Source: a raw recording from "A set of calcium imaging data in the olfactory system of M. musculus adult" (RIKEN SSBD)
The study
In vivo two-photon GCaMP imaging of sensory neuron cell bodies, their axon terminals in glomeruli, and mitral/tufted (M/T) cells, comparing activity during nasal airflow and during odors at several dilutions.

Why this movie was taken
It is one of many recordings in the collection, not chosen for its content. A living, tracheotomized adult mouse expresses GCaMP3 in M/T cells (dendrites in glomeruli, inferred). The odor is 'Hex' (hexanoic acid or hexanal, 1:100, inferred from the label), for 12 s; onset near 55 s is inferred from signal timing, not recorded. Artificial sniffing, one cycle per 0.6 s (inferred). Both panels show the same 342 x 24 µm strip, 0.66 µm per pixel as displayed (enlarged 3x). Top: fluorescence, lightly smoothed. Bottom: dF/F against the 48-53 s mean, blurred 4 µm: black no change, red to yellow to white increase, blue to cyan decrease. 281 frames, 0.100 s apart, each the mean of 3 scans, cover 48.0-75.9 s of an 81 s recording. Detector offset is not subtracted; there is no motion or bleaching correction, so movement or bleaching can mimic change. No glomeruli are marked.

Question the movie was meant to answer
Does fluorescence in M/T cells change around odor exposure and with the sniff cycle, and if so where, when and in which direction?

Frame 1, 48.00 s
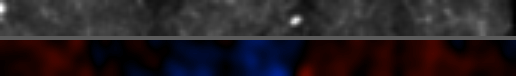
Mitral and tufted (M/T) cells are the olfactory bulb's output neurons. Each normally extends one apical dendrite into a single glomerulus, where its tuft receives glutamate from sensory axons that share one odorant receptor. Spikes and synaptic input let calcium into the tuft, and GCaMP3 brightens as it binds that calcium, lagging by a few hundred milliseconds. Periglomerular and granule cells inhibit M/T cells, so from other work an odor can excite some glomeruli and suppress others. Airflow alone can also drive this circuit, because many sensory neurons respond to mechanical stimulation. The experiment asks how hexanoic acid or hexanal shifts this activity.

The tissue is probably still in its pre-odor state, with only artificial sniffing driving the nose. The mottled, faintly fibrous fluorescence fits a mesh of dendrites, and the dimmer gaps may be glomerular borders or vessels. Two compact bright bodies could be labelled somata or autofluorescent deposits. Calcium signal is slightly below the reference mean across the middle stretch and weakly above it on both flanks, including the close-up. That could reflect sniff phase or spontaneous activity, but noise or slight movement, especially beside the bright body, would look similar. One frame cannot separate these.

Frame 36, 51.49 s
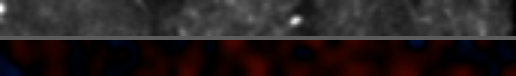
M/T dendrites in the middle stretch already follow the artificial sniff, before any odor. Their calcium signal crests six times between 48.4 and 51.4 s, once every 0.6 s, swinging from about 4-8% below reference to 5-10% above it. The whole territory between the dark gap and the bright body rises and falls together. The opposite flank follows more weakly and slightly later, with one larger crest near 49.0 s. The stretch beyond the bright body follows faintly, and the far end shows no clear cycle.

Sensory axons probably release glutamate with each inhalation. In other mice, airflow alone locks sensory neurons and M/T cells to the sniff, at least partly because the sensory neurons are mechanosensitive [PMC7378796]; trace odor in the air could add to it. Movement is a poor explanation, since the bright body's own brightness changes far less than the dendrites beside it. The reference averages over several sniffs, so a trough below it is not suppression. This rhythm, with crests of varying height, is the background any odor response must exceed.

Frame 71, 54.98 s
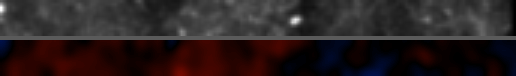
Sniff-locked airflow keeps driving the middle territory's M/T tufts, still before the inferred odor onset. Their calcium signal crests near 52.6, 53.2, 53.8, 54.4 and 55.0 s, one sniff apart, and dips slightly below reference between crests. Crest height varies: it almost fails near 52.0 s, is largest from 52.6 to 53.8 s and is smaller by 54.4 s. Spontaneous activity or local inhibition could set how strongly each sniff is transmitted, but that is a guess.

The cycling territory is about 80 µm long and ends near the dark gaps, so it is probably one glomerulus whose tufts share sensory input. The opposite flank cycles more weakly, with larger crests near 54.4 and 55.0 s. The stretch beyond the bright body crests slightly later than the middle, near 52.1 and 52.7 s, then only faintly. These differences in timing and strength between neighbours fit separate inputs better than a shared focus shift. No response exceeding the sniff rhythm has appeared.

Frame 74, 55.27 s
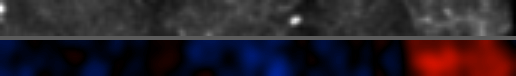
M/T dendrites at the far end of the strip, beyond the bright body, have switched on together, the first activation to exceed the background sniff rhythm. Their calcium signal is near reference through 55.17 s, then rises across about 70 µm by 55.27 s. The rise stops sharply at the border with the darker neighbouring tissue, and the branched processes inside brighten in place. This probably marks one glomerulus, whose tufts are excited together by sensory axons sharing a receptor that hexanoic acid or hexanal activates. Tissue movement is unlikely, because the bright body stays put and the adjacent stretch does not brighten. Odor onset was inferred from signals like this, so the timing cannot independently prove odor drive or give its latency.

The middle and opposite flank fall from above to slightly below reference. This is their expected sniff trough: it comes 0.6 s after the previous one in the middle and is no deeper than earlier troughs, so it gives no sign of lateral inhibition.

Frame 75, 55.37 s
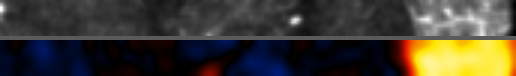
The M/T tufts in the activated territory are now in a steep, shared calcium surge: within 0.1 s their dF/F goes from modest to strong across almost the whole territory, and the branching dendrites stand out in place. Many convergent sensory axons probably release glutamate nearly together, depolarizing the tufts so that spikes and voltage-gated channels admit calcium. From other work, gap junctions and glutamate spillover help sister M/T cells within a glomerulus fire together. GCaMP3 binds calcium cooperatively, so it may exaggerate the steepness, and its lag means firing probably began earlier.

The surge still ends at the same border, with the thin fringe there attributable to the blur, which strengthens the single-glomerulus reading. Elsewhere, M/T signal stays near or slightly below reference, and the middle dip is shallower than 0.1 s ago despite the stronger activation. That gives no support yet to lateral inhibition, although slower inhibition could still appear.

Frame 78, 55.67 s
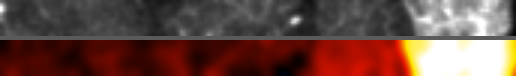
M/T activity now extends beyond the first glomerulus: dendrites between it and the bright body join with a later, weaker calcium rise. This stretch begins near reference, lifts faintly at 55.47 s and climbs through 55.67 s. It brightens fairly evenly up to the dark gap beside the bright body, and fine processes stand out more clearly, so it is probably a second glomerulus with weaker or slower sensory drive. Scattered light from the first glomerulus may contribute, but should fade with distance rather than stop at that gap.

The first territory's tufts keep gaining calcium, most clearly by 55.47 s. Much of their dF/F then reaches the display ceiling, so a plateau cannot be judged.

The middle rises by about 10% at its expected sniff moment, 0.6 s after its last crest, and the opposite flank follows about 0.1 s later. Both stay within the range of earlier crests, so continuing airflow drive explains them, though weak odor excitation could add to it. The bright body barely changes, consistent with a deposit or a silent cell.

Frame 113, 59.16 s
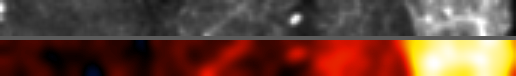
The first glomerulus' M/T tufts answer each sniff with a calcium crest. After a second crest near the display ceiling at about 56.1 s, crests recur every 0.6 s at roughly +120 to 140%, and the troughs between them sink to about +70% by 57.7 s and hold there. Sensory axons probably release glutamate in a burst with each inhalation; receptor adaptation, presynaptic inhibition or local inhibition could trim the later crests. The second glomerulus cycles too, cresting about 0.2 s later. Its crests grow to about +40% near 57.6 s, then level off at +30 to 37%. That separate timing argues against scattered light.

The middle keeps its sniff rhythm, but crests reach about 15% and troughs no longer fall below reference, so weak odor excitation probably adds to airflow drive. The opposite flank has one large crest near 56.3 s and smaller ones after it. An oblique process crossing the middle, probably a dendrite, stands out from odor onset and pulses in step with the first glomerulus, so it probably carries its own calcium. The bright body shifts by nearly 1 µm after 57 s, which may sharpen the view but explains neither the earlier start nor the pulses.

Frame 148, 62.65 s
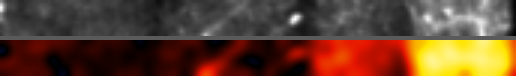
The first glomerulus' M/T tufts keep following every sniff while their response declines slowly: crests ease from about +125% near 59.2 s to +110% near 62.2 s, and troughs from about +73 to +63%. Over the same seconds the second glomerulus strengthens, its crests rising from about +37% to as much as +48% near 61.8 s and its troughs lifting as well. Uniform bleaching or weakening odor delivery fits this divergence poorly. Receptor adaptation or feedback inhibition in the strongly driven glomerulus is more probable, while facilitating sensory input could build the second; slowly growing glutamate signals onto M/T tufts have been seen with hexanoic acid in other mice [PMC8059884].

The middle territory gives two unusually large crests, near 59.9 and 60.5 s, then returns to crests of about 16-19% with troughs just above reference. Variable transmission of each sniff, spontaneous or odor-related, could explain these. The opposite flank also cycles, cresting near 16% from 60.5 s without falling below reference, so it is weakly raised. The oblique process still pulses with the sniff and grows more distinct, which supports calcium of its own over displacement alone.

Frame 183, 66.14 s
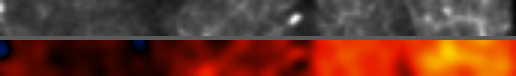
The two odor-driven glomeruli continue on opposite slow courses beneath their sniff rhythm. The first glomerulus' M/T tufts crest every 0.6 s, with crests easing only from about +110 to +100% and troughs from about +60 to +54%. The frame at 66.14 s catches one of these troughs, so its lower level is sniff phase rather than a step in drive. The slow easing fits adaptation or growing inhibition. The second glomerulus strengthens to crests of about +45 to 52%, each about 0.2 s behind the first, so shared bleaching or loss of odor is improbable.

The middle territory's tufts are also climbing slowly: their troughs rise from about 5% to 12-15% above reference, and crests often reach 24-27%. Gradually building odor excitation is probable, although slow focus drift could contribute. The oblique process remains distinct and sniff-locked while its surroundings rise. The opposite flank crests near 20% at 63.0 and 63.5 s, then returns to 11-16%, always on the sniff rhythm; this is a run of larger sniff responses rather than an isolated event.

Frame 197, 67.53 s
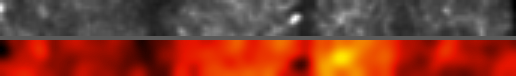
The first glomerulus' M/T tufts give their last two sniff crests, and then the drive fails. Their dF/F is high at 66.33 s, falls to about +53% near 66.7 s and is high again at 66.93 s; it then drops steadily to about +22% by 67.53 s, when the next crest was due. Sensory axons probably release glutamate in a burst with each inhalation, so the missing rise fits odor ending near 67 s, as a 12 s exposure would predict, though offset was not recorded. The oblique process crossing the middle fades with it, supporting an odor-driven dendrite.

The second glomerulus crests at about 66.5, 67.1 and 67.5 s, roughly 0.2 s or a third of a sniff behind the first while both cycle, and stays strong at 67.53 s. Slower sensory input or the timing of inhibition could delay it.

The middle territory's tufts pass through an ordinary trough at 67.33 s, then rise on their expected sniff moment to about 35%, their largest crest so far. Release from odor-related inhibition is a guess; variable airflow-driven transmission could also explain it. The bright body stays put, arguing against a large shift.

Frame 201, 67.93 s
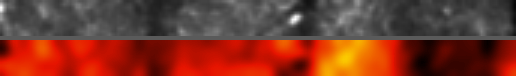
The first glomerulus' M/T tufts are shutting down: their dF/F falls from about +22% at 67.53 s to +8% by 67.93 s, quickly at first and then more slowly. No sniff interrupts this decline from the 66.93 s crest, which strengthens the case that odor drive has ended. The slowing tail fits calcium extrusion and its release from GCaMP3. An oblique strand, probably a dendrite, fades last, and nothing clearly drops below reference, so post-odor suppression is not evident yet.

The second glomerulus stays at about +50%, nearly unchanged. The same sensor has just dimmed much faster next door, so its kinetics alone explain this poorly; continuing sensory release or prolonged M/T firing is more probable.

The middle dendrites ease from their crest to about 25%, a trough higher than any earlier one, while the opposite flank climbs to its largest response yet, about 36% near 67.8 s. As these rises begin just when the first glomerulus shuts down, they are probably an odor-offset response. Similar rises at this moment in three other recordings with this odor label support that. Release from inhibition is a plausible cause, but no inhibitory signal was imaged. The staggered order fits poorly with a uniform focus shift.

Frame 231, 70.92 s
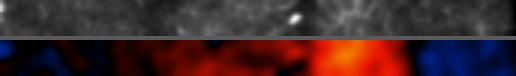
The middle and opposite M/T territories carry a post-odor rebound while the first glomerulus sinks below its starting level. Middle tufts peak at about +43% near 68.2 s, their highest yet, and keep cycling with the sniff at +31 to 35% until 70.0 s before weakening. The opposite flank stays near +30% at its crests through 68.8 s and is near reference by 70.4 s. Release from odor-related inhibition or renewed airflow drive could cause both.

The first glomerulus' tufts reach reference near 68.5 s and drift to about 7% below it by 70.9 s, with no sniff rhythm. In other mice, suppressive M/T calcium signals nearly always came with reduced glutamate input [PMC8059884], so depressed sensory release is a good candidate; lingering inhibition, bleaching or focus drift remain possible.

The second glomerulus does not fade at first: it holds between about +40 and 55% to 70.4 s, then falls to about +37% by 70.9 s. This far outlasts its neighbour's decay, so prolonged sensory release or M/T firing is a better guess than slow GCaMP3. Prolonged glutamate signals after odor offset are known in other glomeruli [PMC8059884].

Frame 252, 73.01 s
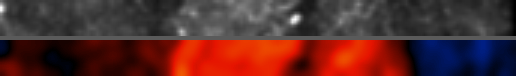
The middle territory's M/T tufts are still riding the sniff rhythm after the presumed end of odor: their calcium signal crests near 71.2, 71.8 and 72.4 s at about +25%, dips between crests and then reaches about +33% at 73.01 s. That last rise starts from about +10% near 72.7 s and spans about 80 µm, with fine processes brightening in place between the dark gaps. This shared, sharply bounded response strengthens the single-glomerulus reading. The 73.01 s rise arrives on the sniff schedule, so it is a larger crest rather than a separate event. Clean airflow acting on mechanosensitive sensory axons is a likely drive; residual odor or variable local inhibition could set its height.

The opposite flank cycles weakly just above reference, its rebound over. The second glomerulus drops to about +28% by 71.1 s, sooner and faster than a smooth fade, then holds near +30 to 37% until about 72.6 s before sagging to about +25%. The first stays 6-8% below reference without a sniff cycle or clear deepening. These separate courses and the stationary bright body fit poorly with a shared focus shift.

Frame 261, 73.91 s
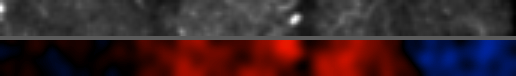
The middle glomerulus' M/T tufts continue cycling with the sniff: their calcium signal is high at 73.01-73.11 s, falls sharply by 73.31 s, climbs to a lower crest at 73.71 s and drops again by 73.91 s. Both the highs and the lows lie 0.6 s apart. With odor presumably gone, airflow activating mechanosensitive sensory axons is a likely drive, although residual odor would be sniff-locked too. A patch beside the bright body fades last.

The opposite flank follows weakly, slightly behind. The second glomerulus crests about 0.2 s after the middle, near 73.2 s, then weakens to about +16% by 73.9 s without the crest expected near 73.8 s. Its remaining drive is therefore fading and no longer follows every sniff; later sensory input or inhibition could explain the lag. A shared focus shift explains these differences poorly. The first glomerulus stays shallowly below reference without a clear cycle, as before odor, so its strong sniff-locked response probably required odor.

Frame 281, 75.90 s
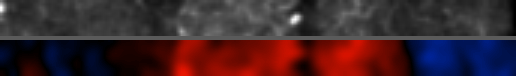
The M/T tufts of separate glomeruli end the movie on separate courses about 9 s after presumed odor offset. The middle territory's calcium signal keeps cresting each sniff, near 74.2, 74.7 and 75.4 s, with troughs near 6% above reference; its crests shrink from about 27 to 17% and it is rising again at 75.90 s. Airflow probably still drives these tufts, with spontaneous activity or local inhibition varying each sniff's effect. The opposite flank gives one larger crest near 74.9 s, about 0.2 s behind the middle, and small ones otherwise.

The second glomerulus dips to about +16% near 74.5 s and returns to about +25% at 74.9 and 75.6 s. These partial rebounds need renewed synaptic input or firing, since GCaMP3 decay cannot restore signal, but they stay well below its level at odor end, so the long response has waned without finishing. The first glomerulus lies about 8-10% below reference without a clear cycle or recovery. Lasting inhibition or weakened sensory release could explain that; uniform bleaching fits its raised neighbour poorly, but local bleaching or slow focus drift remains possible.

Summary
Mitral and tufted (M/T) cells receive glutamate from sensory axons in glomeruli, and GCaMP3 reports the resulting calcium with a lag. Before odor, tufts in the middle territory already rose and fell with every 0.6 s sniff, and the opposite flank did so more weakly; airflow on mechanosensitive sensory axons is the likely drive. At 55.27 s, tufts across about 70 µm at the far end surged together up to a sharp border, so they probably share one glomerulus. They then crested with every sniff until 66.93 s, the crests easing from near the display ceiling to about +100%. A probable second glomerulus joined from about 55.5 s, grew slowly to about +50% and crested about 0.2 s after the first. An oblique dendrite in the middle pulsed with the first glomerulus. The first collapsed between 66.93 and 67.93 s, probably because odor ended, and settled below its starting level. The middle and opposite flank, weakly raised during odor, then rebounded to their largest responses, near 68.2 and 67.8 s. The second held its level until about 70.4 s before waning. Different courses in neighbouring tufts suggest separate sensory inputs, perhaps shaped by local inhibition.

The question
The movie answers most of this. M/T calcium increases around the inferred odor period: strongly in the first glomerulus, moderately and persistently in the second, and weakly in the middle and opposite flank, both of which peak just after offset. Sniff-period modulation is clear. It is present in the middle from start to end, in the opposite flank more weakly, in the first glomerulus only during odor, and in the second mainly during odor. The rhythm matches the inferred sniff period but no airflow trace fixes its phase to inhalation. The only lasting decrease is the first glomerulus' undershoot after about 68.5 s, which reaches roughly 8-10%; dips elsewhere before odor are sniff troughs. Three other recordings labelled with the same odor repeat the main pattern, but onset was inferred from signals and no odor-free trial was examined, so latency and causation remain unproved.

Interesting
1. The second glomerulus builds slowly, lags the first by about a third of a sniff and outlasts it by several seconds; all four recordings show this. Facilitating and prolonged glutamate signals, the former with hexanoic acid, occur in other mice [PMC8059884], so sensory input alone could produce it. Residual odor or prolonged M/T firing are rivals. Imaging glutamate and calcium together, with measured odor and airflow, would separate these.

2. The middle and opposite flank rebound just as odor drive ends, in all four recordings. Odor-offset responses are known in neurons around glomeruli [PMC3578271]. Release from inhibition is a guess, with low to moderate confidence; a change in airflow when the odor valve closes is a serious rival. Clean-air valve switches, varied odor durations and local GABA-receptor block would test it.

3. The strongest responder stays below its pre-odor level for over 7 s, without a sniff cycle. The undershoot recurs in all four recordings, and the next recordings by number start high again, so permanent bleaching is unlikely. Depressed sensory release or lasting inhibition could silence tonic activity, but focus drift is not excluded. Longer motion-corrected recordings with a calcium-independent reference fluorophore, plus odor-free controls, would help.

